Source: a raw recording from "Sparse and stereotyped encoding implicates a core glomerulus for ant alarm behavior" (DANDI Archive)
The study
The authors image odour-evoked calcium signals in the antennal lobe, the brain's first smell centre, of living clonal raider ants (Ooceraea biroi). They ask how alarm pheromones are represented across its glomeruli and how alike this is between individuals.

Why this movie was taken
It is one of many recordings in which an ant received an alarm pheromone, a general odorant or paraffin oil (negative control). Here an adult worker, 97-104 days old, received the general odorant isopropanol, undiluted, from 2.3 to 7.3 s. Olfactory sensory neurons express GCaMP6s; their axons end in the glomeruli and brighten as calcium rises. Right antennal lobe, two-photon; up is lateral, right is anterior, though the picture may be rotated or mirrored. Left panel: fluorescence, dim planes brightened. Right panel: rise over the first two volumes, black 0% or less to white +150%; falls are not shown. Both are maximum projections of 8 of 33 planes (35-140 µm deep, 15 µm apart), so depths overlap and signals between the planes are missed. 40 volumes, about 1.2 s apart, 0 to 47.18 s; pixels 0.385 µm. Sideways shifts were cancelled in each plane; bleaching and depth drift were not corrected. Movement or drift can cause speckle, patches or bright edges on the right.

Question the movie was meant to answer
Does calcium in the sensory axons change around the isopropanol stimulus, and if so where, when and for how long?

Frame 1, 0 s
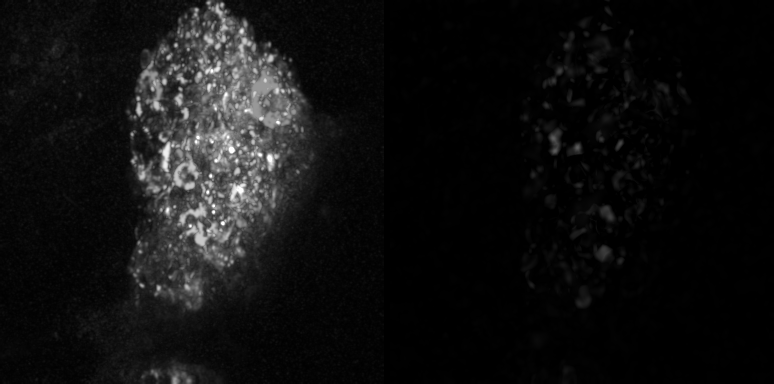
The right antennal lobe is at rest, about two seconds before isopropanol reaches the antenna. Olfactory sensory neurons run from the antenna into this lobe and end in glomeruli, small knots of synapses. In insects generally, neurons sharing an odorant receptor converge on the same glomerulus, and clonal raider ants have roughly 500 glomeruli (PMC11265976). An odorant opens receptor channels in the antenna, spikes travel down the axons, and calcium enters the terminals to release transmitter onto projection neurons and local interneurons. Only the sensory axons carry GCaMP6s, so this movie reports input to the lobe, not its output.

Resting fluorescence already outlines the axons as dense puncta, curved bands and rings, probably terminals lining the rims of glomeruli. One broader anterior-lateral patch looks evenly lit, but its brightness is flat at a display ceiling, so its inner texture cannot be read. Sensor amount and resting calcium both set brightness, so a bright spot is not necessarily active. The separate glow at the medial edge may belong to the opposite lobe.

The rise map holds only faint, scattered patches. This volume is half of its own baseline, so they mark places slightly brighter now than 1.2 s later: spontaneous firing, noise or small movements. The test is whether isopropanol recruits few glomeruli or many, and how long their calcium stays raised.

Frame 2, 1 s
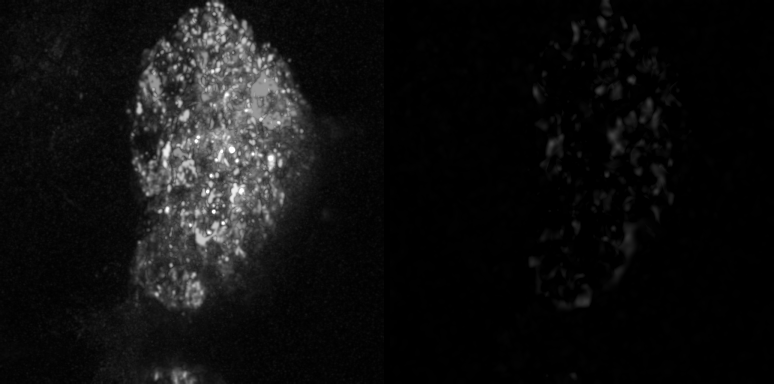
The lobe is still in its pre-odour state, with isopropanol due in about a second, and its glomeruli seem to have shifted in depth rather than fired. One ring of axon terminals on the posterior side has become thinner and broken, another nearer the lateral end looks more filled in, and a curved band in the medial half has mostly gone, while many bright puncta keep their arrangement. Axons cannot rebuild a glomerulus in a second, and calcium would brighten or dim terminals largely in place. More probably the living brain moved, perhaps with muscle contractions or haemolymph pulsation, so each plane now cuts the glomeruli at another level.

The faint rises have moved to different scattered places, as expected when these two volumes define the baseline. Of the explanations offered earlier, this favours movement, though some spontaneous firing could be hidden in it. A convincing odour response must therefore be stronger than these patches, fill a glomerulus and follow the stimulus.

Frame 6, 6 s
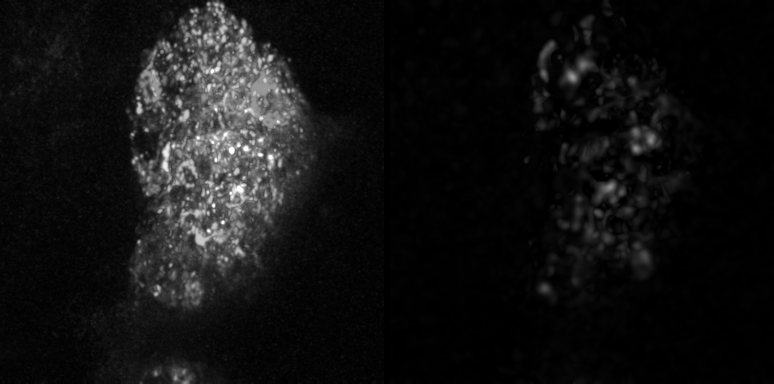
The sensory axons have probably begun to respond to isopropanol, which started at 2.3 s. In the first two volumes after onset the rise map stays nearly empty. At 5 s many small rises reappear where they were at 1 s, because the brain returns to nearly the same depth, but a curved rise along the posterior-lateral margin and a broad patch on the medial-anterior side are new.

By 6 s fluorescence summed over the lobe is about 7% above its level at 4 s, and compact, glomerulus-sized clusters light up on the anterior side, near the lobe's centre and toward the posterior-lateral end. The resting axon pattern then closely matches that at 2 s, so a change of depth does not readily explain these rises, and calcium entry in a few receptor types fits better. Two other ants given isopropanol brighten more widely and slightly earlier, so the response here is sparser and delayed, perhaps by vapour travel. Movement still overlaps it: an elongated anterior spot vanishes, and some mid-lobe rises are striped.

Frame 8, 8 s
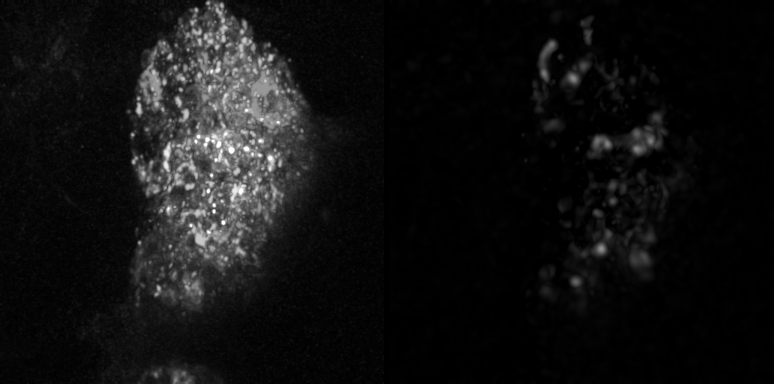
Several groups of sensory axon terminals hold raised calcium as isopropanol ends, which strengthens the case for a sparse odour response. The anterior cluster keeps its place and lobed outline from 6 to 8 s. At 7 s a compact, horseshoe-shaped neighbour joins it toward mid-lobe, where the resting axons brighten by about a third over their level at 2 s, and it is still there at 8 s. That outline fits terminals along a glomerular rim. The curved posterior-lateral margin also stays bright, and the medial-anterior patch reaches its strongest level at 8 s, roughly half above rest.

These sites stay raised although the axon puncta shift between 7 and 8 s, which movement alone would not readily allow. Other rises do depend on depth: the central cluster stays through 7 s and is largely gone one volume later, faster than GCaMP6s usually dims, and the posterior-lateral pair weakens in the same step. Gradual fading in place would further favour calcium.

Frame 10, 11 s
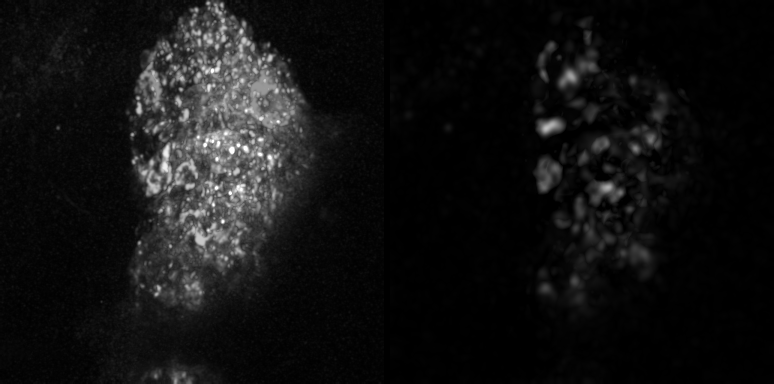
The first responding terminals fade gradually while two new sites brighten at the posterior edge, more than three seconds after isopropanol ended. The anterior cluster and mid-lobe horseshoe dim step by step from 8 to 11 s even though the lobe moves between these volumes, as expected if calcium is clearing.

A patch 9-10 µm across, the size of a glomerulus, switches on at 10 s and persists at 11 s, and its axons brighten by 40-50% to show a ring. Just lateral to it, a compact spot strengthens from 8 s and is intense by 11 s. The surrounding axon puncta at 11 s closely match those at 7 s, when neither site had risen, so calcium entry is likelier than a glomerulus moving into view, although a small local shift is possible. An off-response, slow recruitment or spontaneous firing could cause it; one trial cannot separate these.

The central cluster behaves differently, vanishing at 8-10 s and returning at 11 s with the 7 s depth, so movement strongly affects whether it is seen.

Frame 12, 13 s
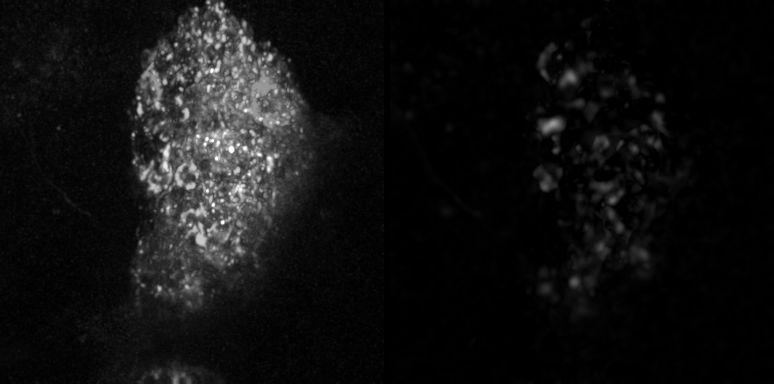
The odour-linked terminals keep fading, and the lobe shifts in depth once more, nearly six seconds after isopropanol ended. The anterior cluster and the broad medial-anterior patch are now well below their peaks, and the horseshoe has lost about half its rise. This steady decline across several depths fits calcium being cleared from the terminals.

Movement adds faster changes. The central cluster holds through 12 s, then breaks into weak fragments within one volume, while many small rises dim across the lobe. By 13 s the axon puncta are rearranged, the medial glow has widened into an arc, and a thin filament outside the lobe, perhaps a trachea or nerve branch, has sharpened. Axonal calcium would not explain those last two changes together.

The glomerulus-sized posterior patch weakens by about a third and becomes lobed, a mixture of fading and a changed slice. The compact spot just lateral to it peaks at 12 s and then dims in place. Its late peak ties it only loosely to the odour.

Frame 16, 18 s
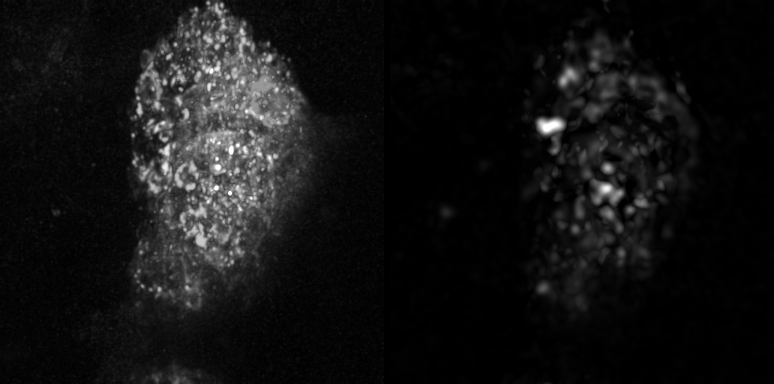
The lobe has probably moved again, more than ten seconds after isopropanol ended, because sensory axons brighten and dim in opposite directions among close neighbours. The axon puncta largely hold their arrangement from 13 to 17 s, and the map stays fairly quiet. By 18 s the puncta have rearranged, the medial glow has narrowed and the filament outside the lobe has gone. In that same volume the central cluster flares again, with many small spots around it and a broad band along the anterior-lateral side.

The central cluster and the compact posterior spot also rose together at 11-12 s, which suggests that depth controls how much of both is seen. The posterior spot dips at 16 s, then climbs to its strongest level, so it shows little sign of its calcium clearing. The patch medial to it holds through 16 s, then falls to less than half, as fading and movement together could produce. The mid-lobe horseshoe still keeps about half its peak rise.

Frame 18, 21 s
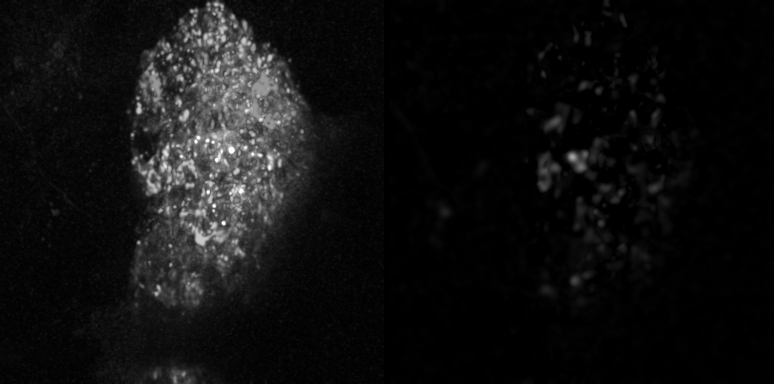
One small group of sensory terminals probably fires on its own, and then the lobe shifts in depth, 12-13 s after isopropanol ended. Medial and slightly anterior to the compact posterior spot, a rise appears at 19 s while the axon pattern around it is almost unchanged, and the resting axons there brighten by nearly a third. Movement explains this poorly. The group persists as a three-lobed cluster at 21 s. Spontaneous firing is the simplest cause, because its timing gives no link to isopropanol.

The rest of the change between 19 and 21 s looks like movement. The compact posterior spot, the strongest rise, and the central cluster almost vanish within one volume, and the anterior-lateral band is gone. GCaMP6s normally fades more gradually, and the axon puncta rearrange in the same step while a faint filament outside the lobe returns, as at 13 s. The axon pattern again resembles that at 1 and 10 s, so the quieter map probably means a return toward baseline depth. At this depth the mid-lobe horseshoe has almost faded.

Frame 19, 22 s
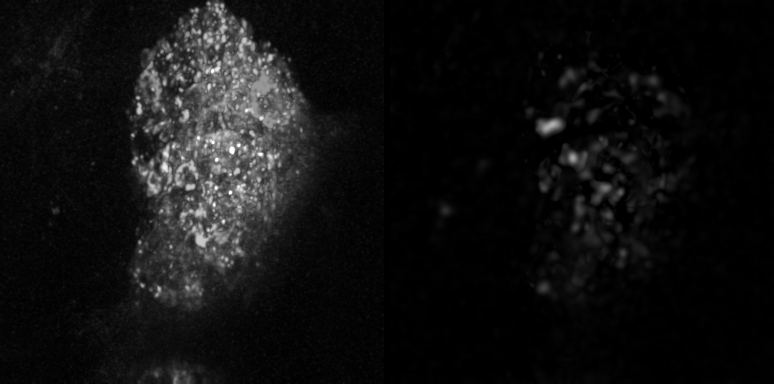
The lobe has probably moved in depth again, about 15 s after isopropanol ended, bringing the compact posterior spot back into the imaged planes. It regains a strong rise within one volume of nearly vanishing. The axon pattern now closely matches that at 11 s, and the spot is about as strong as it was then, so whatever brightened it has hardly declined and depth decides how much is seen. The lateral and posterior axon puncta rearrange in the same step, the filament outside the lobe fades, and many weak rises appear together in the central lobe and along its lateral and anterior margins. A shared displacement explains this more simply than separate bursts in many receptor types.

The cluster medial to the spot that lit up at 19 s keeps its overall rise but changes shape, from three lobes to mostly one. Its calcium is probably still raised, viewed in another slice. The quieter map at 21 s was at most a brief pass near baseline depth. Nothing here adds evidence for an odour response.

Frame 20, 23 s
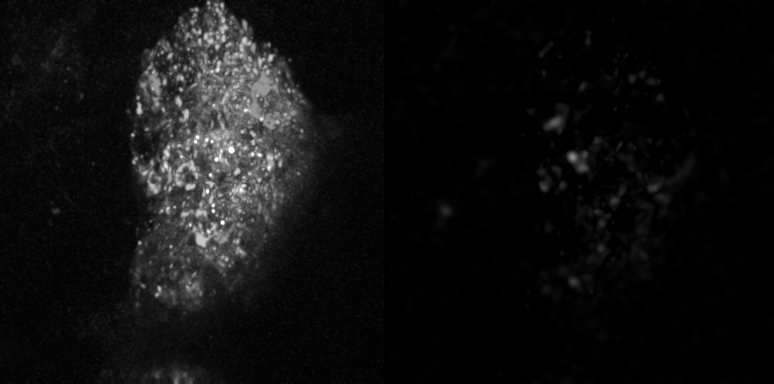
The lobe has probably moved part of the way back toward its 21 s depth, about 16 s after isopropanol ended, and the sensory axons show no new odour-linked activity. The many weak rises across the central lobe and its lateral margin largely fade within one volume. The compact posterior spot loses more than half its rise, faster than clearing calcium would usually allow. The spot also narrows and gains a dim lateral extension, while axon puncta in the mid-lobe rearrange, so a changed slice through its glomerulus fits better.

The neighbouring cluster, medial and slightly anterior, regains its three lobes as the other rises fade, and its overall rise is only slightly lower. It had this form at 21 s, when the map was also quiet, and mostly lost it at 22 s. Its shape therefore probably depends on depth, while its calcium appears to be falling slowly since 19 s. A faint new arc follows the lobe's anterior border, as expected if tissue shifted there.

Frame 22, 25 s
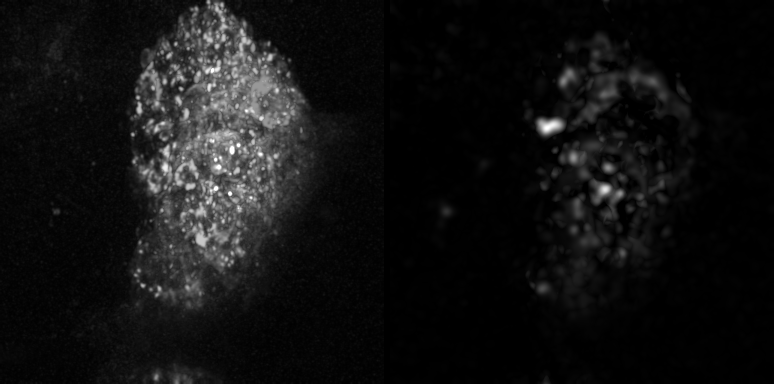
The lobe has probably swung back to the depth it had at 18 s, about 18 s after isopropanol ended, so the sensory axons' strong rises here are unlikely to be a delayed odour response. At 24 s the axon puncta mostly hold their arrangement, and only a few small rises grow, chiefly along the posterior edge. By 25 s the compact posterior spot is intense and two-lobed, the central cluster flares, and a broad anterior-lateral band returns, while puncta rearrange across the lobe.

The three-lobed cluster is dimmer at 24 s, then becomes mainly one lobe with a stronger overall rise, again as its slice changes. Synchronised spontaneous firing could recruit the same terminals repeatedly, but would not readily rearrange the resting axon pattern.

The posterior spot and central cluster have now risen together at 11-12, 18 and 25 s, suggesting a slow, recurring body movement, perhaps muscular. Recurrence without odour also weakens the central cluster at 6 s, if it is the same structure.

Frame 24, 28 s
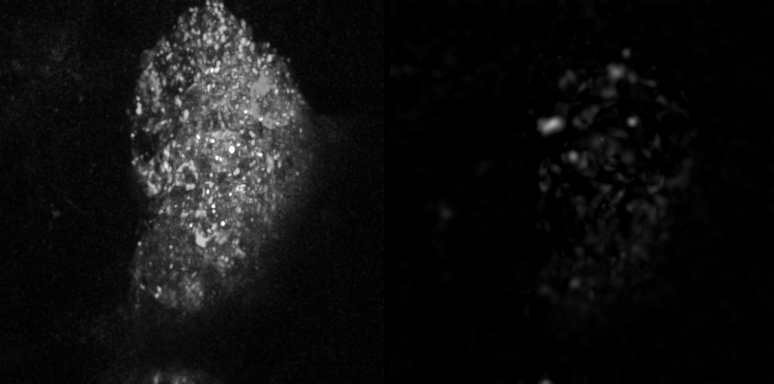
The lobe probably holds its displaced position until 27 s and then shifts again by 28 s, about 21 s after isopropanol ended, so the sensory axons still give no odour-linked signal. Through 27 s the axon puncta barely change and the compact posterior spot, central cluster and anterior-lateral band persist, the spot slightly stronger. One volume later the cluster and band are almost gone, while puncta rearrange across the lobe and its medial end looks more filled in. Falling calcium alone would not redraw the resting axons.

The posterior spot behaves differently, keeping its place and roughly half its rise. Slower calcium clearance could do this, but so could a glomerulus deep enough to stay partly within the imaged planes. Small rises also appear near the lateral end and in the previously dark anterior-lateral area, probably newly exposed terminals. The three-lobed cluster stays mainly one lobe and weakens by about a third, a mixture of depth change and the slow fading that followed its onset at 19 s.

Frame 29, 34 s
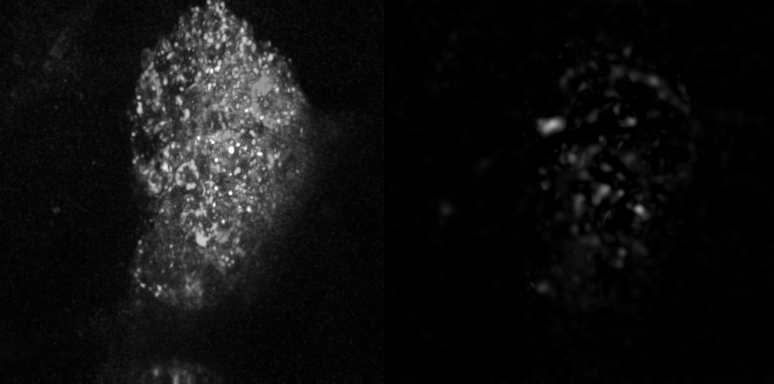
The lobe is probably still moving, now with changes from one volume to the next, and the sensory axons show no pattern that can be tied to isopropanol, which ended about 27 s ago. Many rises swell together at 29 s, including a cluster in the central lobe, then collapse by 30-31 s. The central rise returns at 33-34 s, when an arc also outlines the anterior-lateral margin. The posterior spot falls by more than half at 30 s, recovers at 31 s, dips at 33 s and strengthens again. Repeated firing could do this, but axon puncta rearrange and the separate medial glow widens, favouring movement. If this is the earlier central cluster, its return at 29 and 34 s breaks the roughly 7 s spacing, so the slow rhythm I suggested at 25 s may instead be irregular movement or an undersampled faster pulsation.

One small anterior spot, slightly toward the medial side, was also bright at 18-19 and 27 s. It stays in place from 30 to 34 s while its neighbours come and go, and ends stronger than at 22 or 25 s, when the axon pattern was similar. Spontaneous calcium entry is therefore likely, but its timing does not suggest an odour response.

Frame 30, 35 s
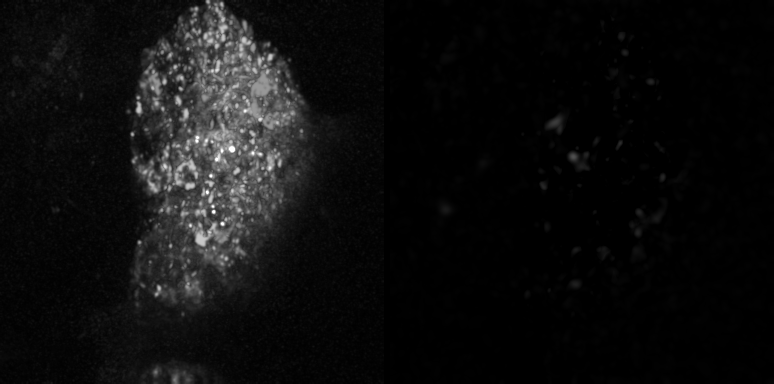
The lobe has probably moved back toward its 23 s depth, about 28 s after isopropanol ended, and the sensory axons again show no odour-linked change. The central cluster, the anterior-lateral arc and most small rises vanish within one volume, faster than GCaMP6s would normally report calcium clearing. In the same step the axon puncta rearrange, a ring of terminals on the posterior side looks thicker, and the separate medial glow narrows. The compact posterior spot loses well over half its rise and becomes slanted and forked, as expected if a different slice through its glomerulus is now imaged.

The small anterior spot that stayed bright from 30 to 34 s also dims to a faint remnant, so depth strongly affects how much of its signal is seen, even if its calcium is raised. The neighbouring cluster medial to the posterior spot keeps its brightest lobe and regains its dimmer ones, resembling 21 and 23 s but weaker. A recurring depth explains the returning shape, and slow calcium clearance since 19 s explains the lower strength.

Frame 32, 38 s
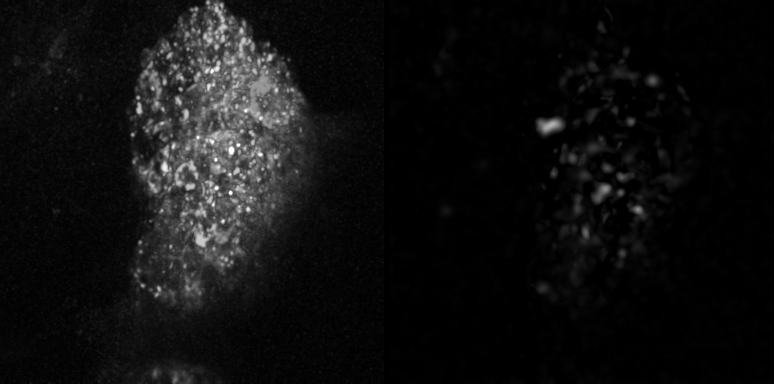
The lobe has probably swung back to its 22 and 25 s depth, about 31 s after isopropanol ended, so these strong rises in the sensory axons are unlikely to be a response to it. The shift seems to take two volumes. At 36 s the compact posterior spot broadens and small rises appear along the posterior margin and laterally. By 38 s the spot is intense and two-lobed, a cluster flares in the central lobe, and weak rises spread through the mid-lobe. The resting axon puncta are rearranged by then, which firing would not explain. The spot is about as strong as at 11 and 22 s, when the axons had a similar pattern.

One site stands apart. A compact oval on the posterior-medial side brightens at 36 s, although the axons around it match those at 30 s, when it was dark, so spontaneous calcium entry is likely there. The three-lobed cluster again fades to mainly one lobe, as at 22 and 25 s, and the small anterior spot, nearly lost at 35 s, regains its rise, both depending on depth.

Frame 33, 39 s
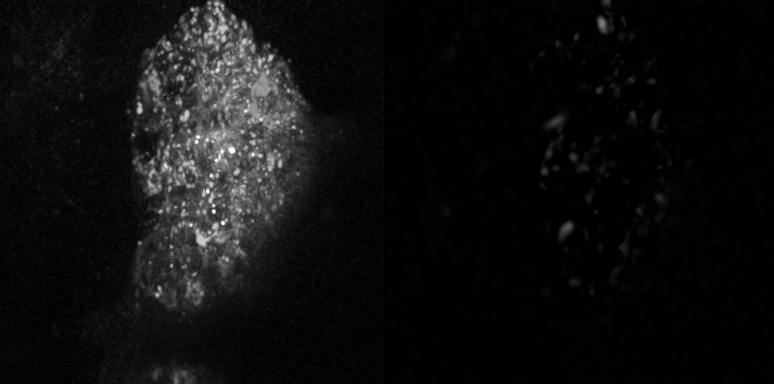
The lobe has probably swung back to its 24 s depth within one volume, about 32 s after isopropanol ended, so the sensory axons again give no odour-linked signal. The central cluster vanishes, and the compact posterior spot loses well over half its rise and becomes a slanted streak. The axon puncta rearrange in the same step, a posterior ring of terminals breaks up, and the separate medial glow narrows. Clearing calcium would not do all of this together.

Two bright sites are not explained by that return. The oval on the posterior-medial side and a spot near the lateral end are both much brighter than at 24 s, although the axons around them look nearly the same, so spontaneous firing in these terminals is likely. Two elongated patches in the anterior-lateral area and a chain along the posterior margin also brighten and are more probably newly exposed terminals. The small anterior spot dims in place, and the three-lobed cluster keeps its main lobe and regains a faint neighbour, as at 35 s.

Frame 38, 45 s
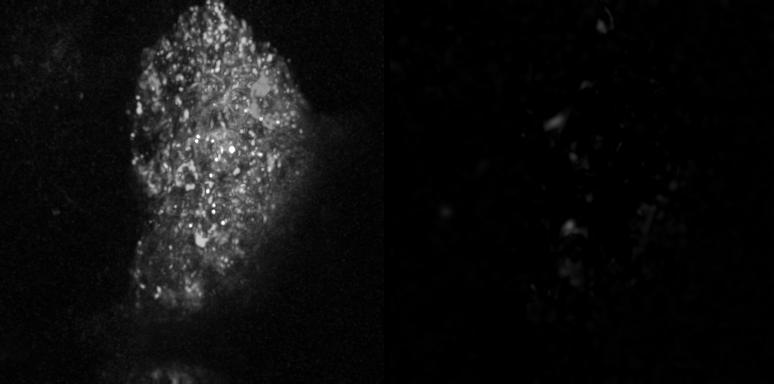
The lobe has probably kept shifting in depth, ending near its 23 and 35 s position, and about 38 s after isopropanol ended the sensory axons show nothing that can be tied to it. Rises spread through the lobe at 40 s, thin out at 41 s, return in a partly different pattern at 42-44 s and almost all vanish by 45 s, faster than GCaMP6s normally fades. A posterior ring of axon terminals reappears at 41 s, when the filament outside the lobe sharpens and the medial glow widens into an arc, so tissue beyond these axons changes too.

The compact posterior spot strengthens to 42-44 s, then returns to a weaker slanted streak, as expected from changing slices through its glomerulus. The posterior-medial oval stays raised but becomes lobed. The spot near the lateral end peaks at 40 s, then declines over several volumes and narrows into a hook. Slow clearance of spontaneously raised calcium fits that decline, though depth changes contribute, and its late onset argues against an odour response.

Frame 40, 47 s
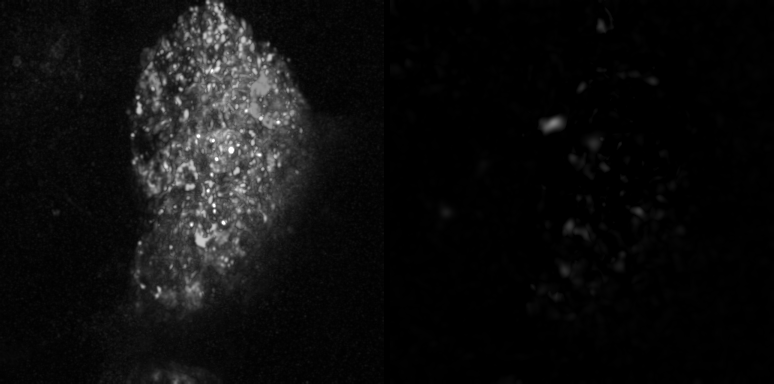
The lobe has probably passed through two more depths in as many volumes, and the recording ends, about 40 s after isopropanol, with no sensory-axon signal still clearly tied to the odour. At 46 s small rises scatter along the anterior-lateral side and at the medial end, and the spot near the lateral end brightens as the axon pattern of 40 s returns, while the posterior ring of terminals breaks up. By 47 s most of these have faded, the ring is whole again, a rounded glomerulus-like outline stands out in mid-lobe, and the separate medial glow widens. The compact posterior spot, little changed at 46 s, becomes strong and blocky in that last step.

Across the movie, the best odour-linked signals are the anterior cluster, mid-lobe horseshoe, posterior-lateral margin and medial-anterior patch, which brightened at 5-7 s at matched depths and faded over many seconds. The posterior patch and compact spot lit up only after the odour and may be delayed responses or spontaneous activity. Movement distorts every size and time, and falls or signals between planes could be missed.

